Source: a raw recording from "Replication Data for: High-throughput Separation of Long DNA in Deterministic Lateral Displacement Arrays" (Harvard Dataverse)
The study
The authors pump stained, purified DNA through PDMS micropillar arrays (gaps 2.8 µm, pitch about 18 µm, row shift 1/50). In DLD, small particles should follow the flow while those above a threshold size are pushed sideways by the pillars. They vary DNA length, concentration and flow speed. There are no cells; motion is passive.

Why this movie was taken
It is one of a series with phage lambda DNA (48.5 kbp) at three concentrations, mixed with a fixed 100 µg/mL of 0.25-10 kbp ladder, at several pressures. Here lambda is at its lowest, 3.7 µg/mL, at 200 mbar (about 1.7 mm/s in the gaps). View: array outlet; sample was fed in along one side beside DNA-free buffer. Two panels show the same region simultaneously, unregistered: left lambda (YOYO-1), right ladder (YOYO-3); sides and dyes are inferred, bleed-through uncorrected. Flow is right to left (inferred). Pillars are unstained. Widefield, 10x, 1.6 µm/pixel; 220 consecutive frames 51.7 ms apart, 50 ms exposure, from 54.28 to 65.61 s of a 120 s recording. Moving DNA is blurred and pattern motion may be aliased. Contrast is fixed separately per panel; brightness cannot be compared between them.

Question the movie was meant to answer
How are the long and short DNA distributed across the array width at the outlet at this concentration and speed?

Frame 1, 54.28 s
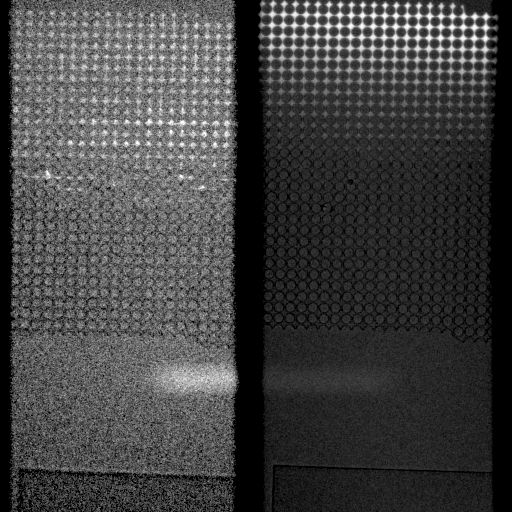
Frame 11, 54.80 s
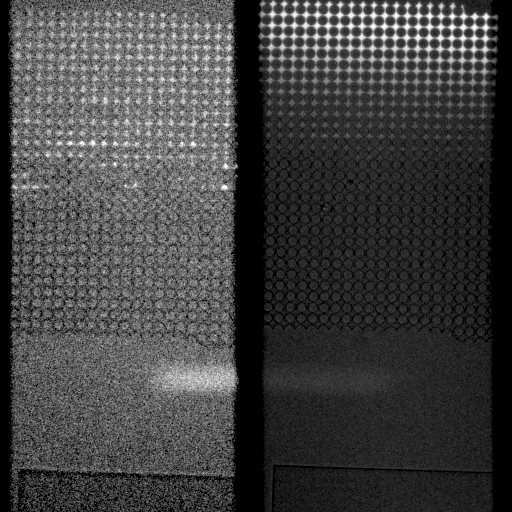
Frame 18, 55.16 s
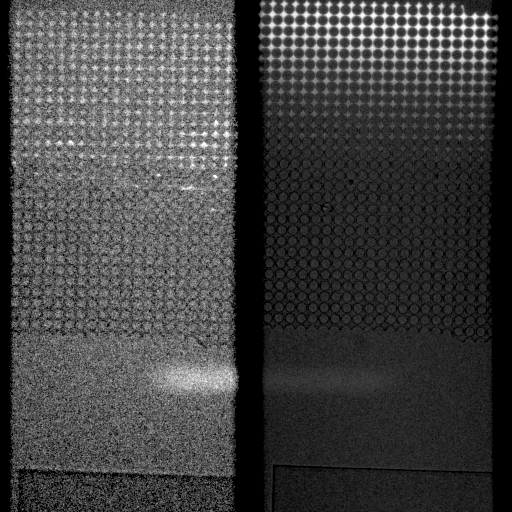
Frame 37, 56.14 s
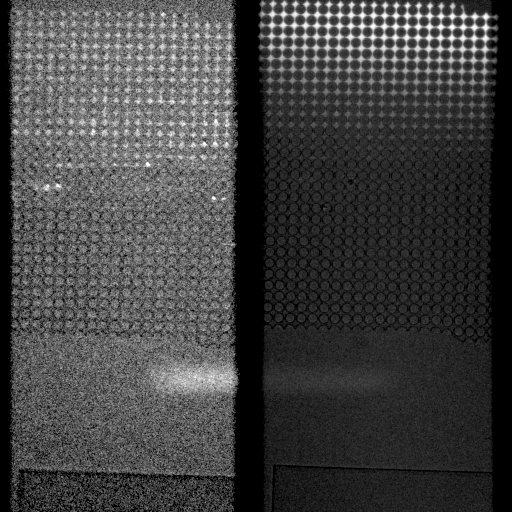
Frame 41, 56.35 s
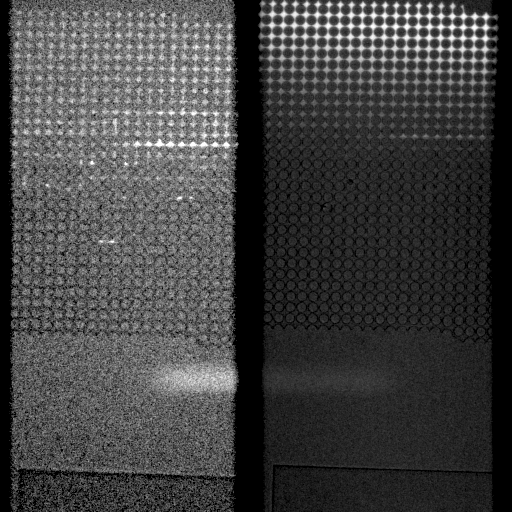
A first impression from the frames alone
Lambda leaves in repeated dense bursts while the ladder stream stays steady. Seen: dense multi-pillar stretches of lambda signal enter and drain repeatedly (for example 55.16, 56.35, 58.47, 60.38, 62.97 and 65.40 s), while the ladder gradient shows no matching change on the sample side. A fluctuating pump or a wandering sample stream should move both DNAs. Something therefore acts mainly on long DNA or on the displaced band. Established: at about 1.7 mm/s in 2.8 µm gaps, lambda should be strongly stretched, and DNA solutions in pillar arrays can develop elastic instabilities at higher concentration. Inference: candidates are upstream trapping and release, loose entanglement supported by the 100 µg/mL ladder, or a weak elastic wave that shows only where lambda is enriched. Lambda at 3.7 µg/mL is dilute on its own, so clustering this strong is unexpected unless the ladder or the lateral focusing helps. Random arrival has not been excluded.

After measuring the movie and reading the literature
Sorted long DNA leaves in lane-by-lane bursts
In this recording, long DNA pushed sideways by a pillar array leaves in dense packets that each keep to their own lane and are largely unrelated to packets in neighbouring lanes, while the sample-side short DNA stays steady; clumping is the favoured but untested cause.

First, what could not be tested. The cause needs inlet footage, a lambda-only two-colour control and a single-molecule brightness standard; none was available. The dilute sample is represented by one 11-second excerpt.

What is seen is clear. Long lambda DNA, displaced by the pillars, leaves unevenly: +8-unit crossings number 112 in 10 displaced lanes and 0 in 8 empty lanes. Signals range from compact bright spots to trains spanning many pillars. In the dense lanes they cross 120 pixels largely intact (r 0.38-0.71), so they form upstream; the outermost lanes could not be followed this way.

The lanes mostly ignore one another. Only 3 of 45 pairs exceed chance, against 2.2 expected, although the summed variance is 1.33 times independence, so weak coupling remains possible. A pump fault, wandering stream or device-wide elastic wave as main cause should couple them strongly. One of eight spectra is nominally periodic. Sample-side ladder varies 0.3-0.7%.

The first reader's ladder contrast needs correcting: in burst lanes the ladder panel repeats the bursts (r 0.87-0.96, 6 of 6 lanes 112-165). Bleed-through is the obvious cause, yet red per green falls from about 0.14 to 0.05 toward the outer lanes while the static panel ratio stays flat. Carried short DNA or dye exchange is possible, not shown.

Random single arrival would give fluctuations near 4% by a flux inferred from listed values. All 10 lanes exceed this, at 9-45% depending on lane and baseline, and the brightest objects appear to hold 100 or more lambda-equivalents. If true flux were much lower, random arrival would return. I favour clumps at about 50% and upstream trapping at 30%.

Other movies show uneven lanes in 4 of 4, weakest at 10 mbar. Independence holds in 3 of 4; at 3000 mbar 8 of 45 pairs are coupled, which goes against a single account for all conditions.

Could processing have made it? Gamma was undone, contrast is fixed and frames are consecutive. Motion blur and widefield projection lengthen and merge objects, so packet counts and lengths are not molecular; they cannot put bursts into some lanes and none into empty ones. A short excerpt can hide slow rhythms.

The source paper reports density variation along displaced streams of semidilute 166 kbp DNA, calls dilute 166 kbp streams stable, and proposes super-molecules. What remains is modest: an averaged outlet profile hides a granular, lane-by-lane stream in a nominally dilute sample.

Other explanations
1. Upstream or inlet trapping with intermittent release, 30%. For: packets arrive formed. Against: does not by itself give compact very bright objects. Not testable without inlet footage.
2. Random arrival of single lambda, 15%. For: little coupling and no rhythm. Against: 10 of 10 lanes exceed the estimate and dense-lane correlation outlasts object passage. Both flux and brightness rest on listed values; it survives if the true flux is several to tens of times lower.
3. Elastic wave or instability, about 3% as the main cause here. Against: 3 of 45 coupled pairs, one of 8 spectra nominal, steady sample-side ladder. It is a live possibility at 3000 mbar, where 8 of 45 pairs are coupled.
4. Pump, lamp, stream wander, focus or processing artefact, about 2%. A common change should move lanes together; slow ladder drift is only 0.7-1.8%. A small shared part is allowed by the 1.33 variance ratio.

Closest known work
Nearest: PMC9611613 (source, opened): same data; density variation along the displaced stream and the super-molecule idea. Left as new: lane-by-lane bursts with little coupling, in the nominally dilute lambda sample at 1.7 mm/s, and the outward fall of red/green.
PMC10603618 (opened by passages): lambda waves in pillar arrays above overlap concentration, about 1 Hz; device-scale, unlike these lanes.
PMC10893274 (opened by passages): 400 µg/mL lambda, waves and zig-zags by array geometry; same difference.
PMC6465312 (opened by passages): threading of linear into ring DNA at 0.025 overlap concentration; not clustering, and not seen in linear chains.
PMC13118485 (not opened, abstract only): DLD sorting of microsphere clusters.

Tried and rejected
Strong common mode: rejected for this movie, weak coupling not excluded. Periodicity: not convincing. Lane-to-lane transfer: best lagged r is no higher for adjacent lanes (median 0.24) than for lanes three or more apart (0.27), so none shown. Robust-SD burst detector: failed to separate burst from empty lanes, 20 against 23. Constant bleed-through and panel illumination as sole cause of the slope drop: disfavoured, no crosstalk control. Split-row CV failed on the tilted 117 µg/mL, 50 mbar movie. Speed fits in weak lanes unreliable. Searches found no report of lane-wise bursts of dilute DNA in DLD.

